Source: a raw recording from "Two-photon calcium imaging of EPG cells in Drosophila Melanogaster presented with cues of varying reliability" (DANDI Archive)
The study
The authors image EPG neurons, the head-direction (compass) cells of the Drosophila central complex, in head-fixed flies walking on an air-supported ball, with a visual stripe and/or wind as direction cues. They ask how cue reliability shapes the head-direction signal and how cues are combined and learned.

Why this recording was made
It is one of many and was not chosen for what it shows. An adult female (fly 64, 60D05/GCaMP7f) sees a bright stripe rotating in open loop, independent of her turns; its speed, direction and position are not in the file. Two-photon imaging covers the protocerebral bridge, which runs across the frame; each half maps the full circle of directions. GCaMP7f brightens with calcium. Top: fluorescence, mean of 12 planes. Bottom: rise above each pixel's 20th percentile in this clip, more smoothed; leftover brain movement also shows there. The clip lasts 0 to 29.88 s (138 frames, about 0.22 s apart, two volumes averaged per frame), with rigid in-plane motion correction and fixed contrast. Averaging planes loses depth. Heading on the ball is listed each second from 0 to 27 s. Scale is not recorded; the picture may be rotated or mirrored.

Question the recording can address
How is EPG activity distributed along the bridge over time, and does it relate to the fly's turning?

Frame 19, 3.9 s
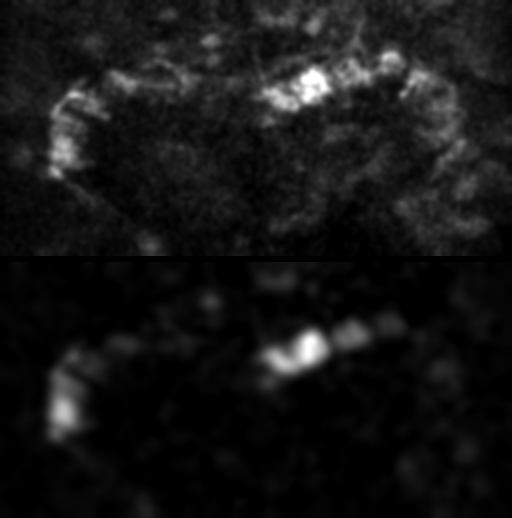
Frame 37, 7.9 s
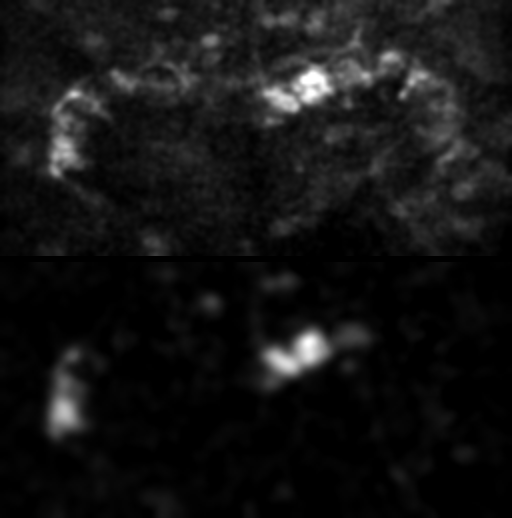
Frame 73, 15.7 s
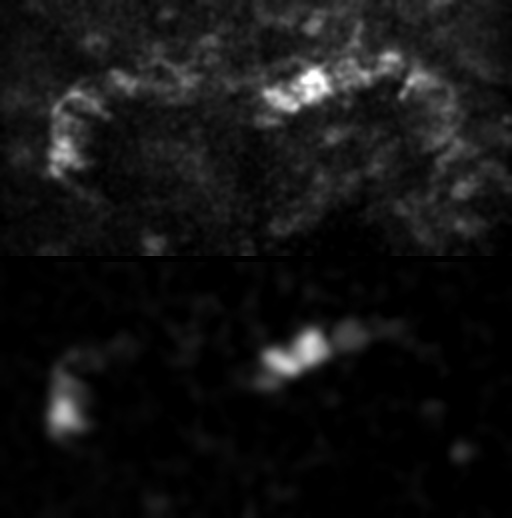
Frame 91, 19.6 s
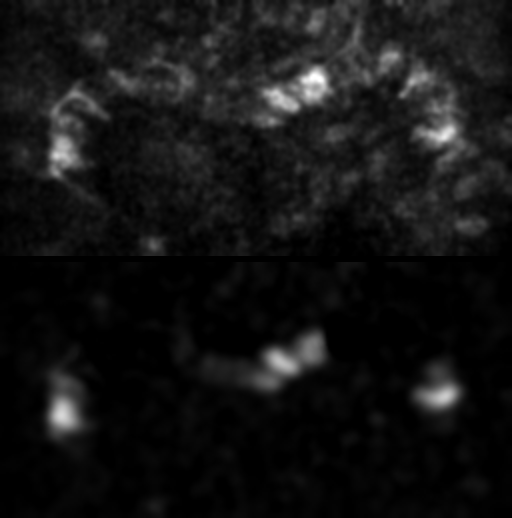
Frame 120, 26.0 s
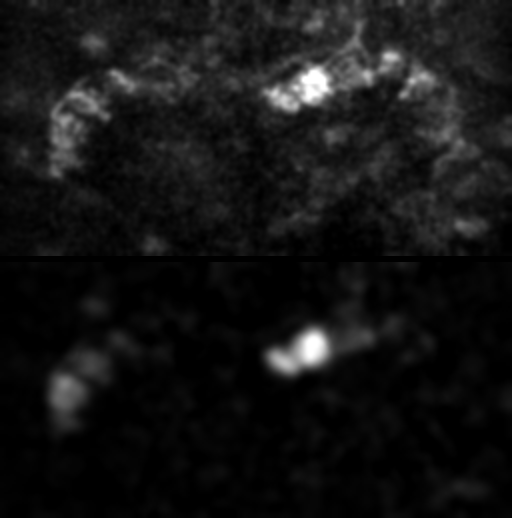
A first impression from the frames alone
The same resting state ends by three routes: forward rotation, mixed hop, or backward sweep. Frames: departures near 1 and 20 s recruit neighbours through the seam. Those near 8.7, 12.4, 16.6 and 23.8 s light middle glomeruli almost together with the far side of the seam. Those at 3.9-5.0 and 27.3-28.1 s run backward with the far side nearly dark. All arrive in similar middle glomeruli. Inference: a periodic cue that recaptures the bump from nearly the opposite side would put the ring near a choice point, where small differences in held position, self-motion or noise select the route. The background does not predict variable routes.

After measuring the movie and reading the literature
Fly compass signal catches stripe forward or backward
When a stripe circles a fly, the activity marking direction in its brain stalls at about the same place each lap, then on different laps follows the stripe onward, runs backward to meet it, or blurs across the whole structure before rejoining.

EPG neurons carry one bump of activity that stands for the fly's heading. Here a stripe circles the fly, and the claim is that the bump leaves its stalling point by three routes.

Two routes are shown. Of 7 complete laps, 2 end with the bump moving onward in order and 2 with it running backward; these labels survive all 18 analysis settings. The other 3 begin with a backward creep and then light most of the bridge. They are not proof of a third route. Simulation shows that one bump skipping 200° in a quarter of a second or less, seen through calcium decay and frames averaged over 0.22 s, gives equally weak vector strength. Two of the three fit a forward skip slightly better and one cannot be assigned.

All routes rejoin on schedule, every 3.85-4.03 s. A second clip of the same fly, driven the other way, gives 4 backward exits and 1 forward among five fitted, with small margins for some. Two late exits there could not be classified. Other flies did not track cleanly, so this is one fly.

The first reader proposed a choice point with the stripe nearly opposite the bump. I tested this with a clock fitted without the lap being scored. All 3 forward exits kept lag at or below 64°, so the bump never lost the cue. The other 9 of 12 laps reached at least 136°; 6 returned backward and 3 were mixed. The first fork is therefore keeping or losing the cue. A near-opposite choice may exist only after loss, and recapture from both sides rests on the unresolved laps. Because running backward itself increases lag, the rule is partly circular. The clock is a stand-in for the stripe, whose position is missing.

Turning does not clearly set the route. An early association weakened when two doubtful laps were removed: 1 of 15 windows gives p below 0.05, and main-movie p is 0.095 at best. Regressions of bump speed on turning are null. One backward exit came with almost no turning.

The likely cause is a part of the ring where the stripe drives the compass weakly; this is inferred. Imaging artefact is unlikely, since both bridge halves agree and the pattern mirrors with reversed drive, but plane and frame averaging do limit what can be said about hops.

The nearest known result is the distance-dependent slide or jump in a fly ring model, reported to match optogenetic work. What is left as new is repeated forward and backward returns under one rotating cue. I found none of this in the source text; its Extended Data Fig. 7, which uses this stimulus, could not be seen.

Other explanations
1. Averaging and calcium blur make the mixed class: single-bump skips in 0.1-0.25 s reproduce the low vector strength. About 60% for the mixed exits. It does not explain backward exits, which have a reversed lighting order.

2. The stripe reverses. Against: constant-speed protocol and regular crossings. About 3%; cannot be checked directly.

3. Turning alone sets the route. Against: null regressions, weak corrected test, and a backward exit near 11-12 s in rec_15982068 with almost no turning. About 10%.

4. Noise at a near-180° choice point for every exit (first reader). Against: 3 of 3 forward exits keep lag at or below 64°. About 5% for all exits; about 35% for lost-lock cycles only.

5. Slow state or mapping change. For: rec_15982068 goes from four backward exits to forward ones. Against: the main clip ends backward. About 20% as a contributor.

6. Forward exits are hops to a moving target, not rotations. For: near-equal fits, better without decay. About 25%.

7. Motion, focus or bleaching. Against: both bridge halves agree and the pattern mirrors with reversed drive. Under 2%.

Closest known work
Nearest: PMC9286743 (opened at passages), a fly ring model in which short cue shifts move the bump smoothly and larger ones make a new bump appear as the old one fades, switching near 90°, said to match Kim et al. 2017 (not opened). Same: distance decides the kind of recapture. New here: continuous rotating cue, real fly, forward and backward returns on successive laps.

PMC5306390 (opened at passages): spiking bridge model; the bump slides or jumps to cues. Simulation only; cites competitor jumps seen in flies.

PMC10060160 (opened at passages): mouse head-direction resets are continuous rotations without secondary bumps. The blurred exits here may or may not differ, since blur can come from averaging.

PMC11365315 (opened; only opening passages returned): model of cue conflict.

PMC12321575 (opened): source; not described in text found.

PMC4704792 (tried, not in the open collection).

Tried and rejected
- Static two-component (fading old, rising new) model: never best in 7 main exits; best in 4 of 90 setting-by-exit fits in the second clip.
- Moving-target hop: ties with forward for mixed exits and is better in several without calcium decay.
- Low vector strength as proof of a hop: rejected by simulation.
- Recovery test: simulated sweeps were often, not always, recovered; forward fits of backward events were misread in several cases.
- Turning as the switch: weakened once two doubtful labels were removed.
- Hold-to-arrival distance as predictor: partly circular.
- Two late exits of rec_15982068 left out of a check for poor end points.

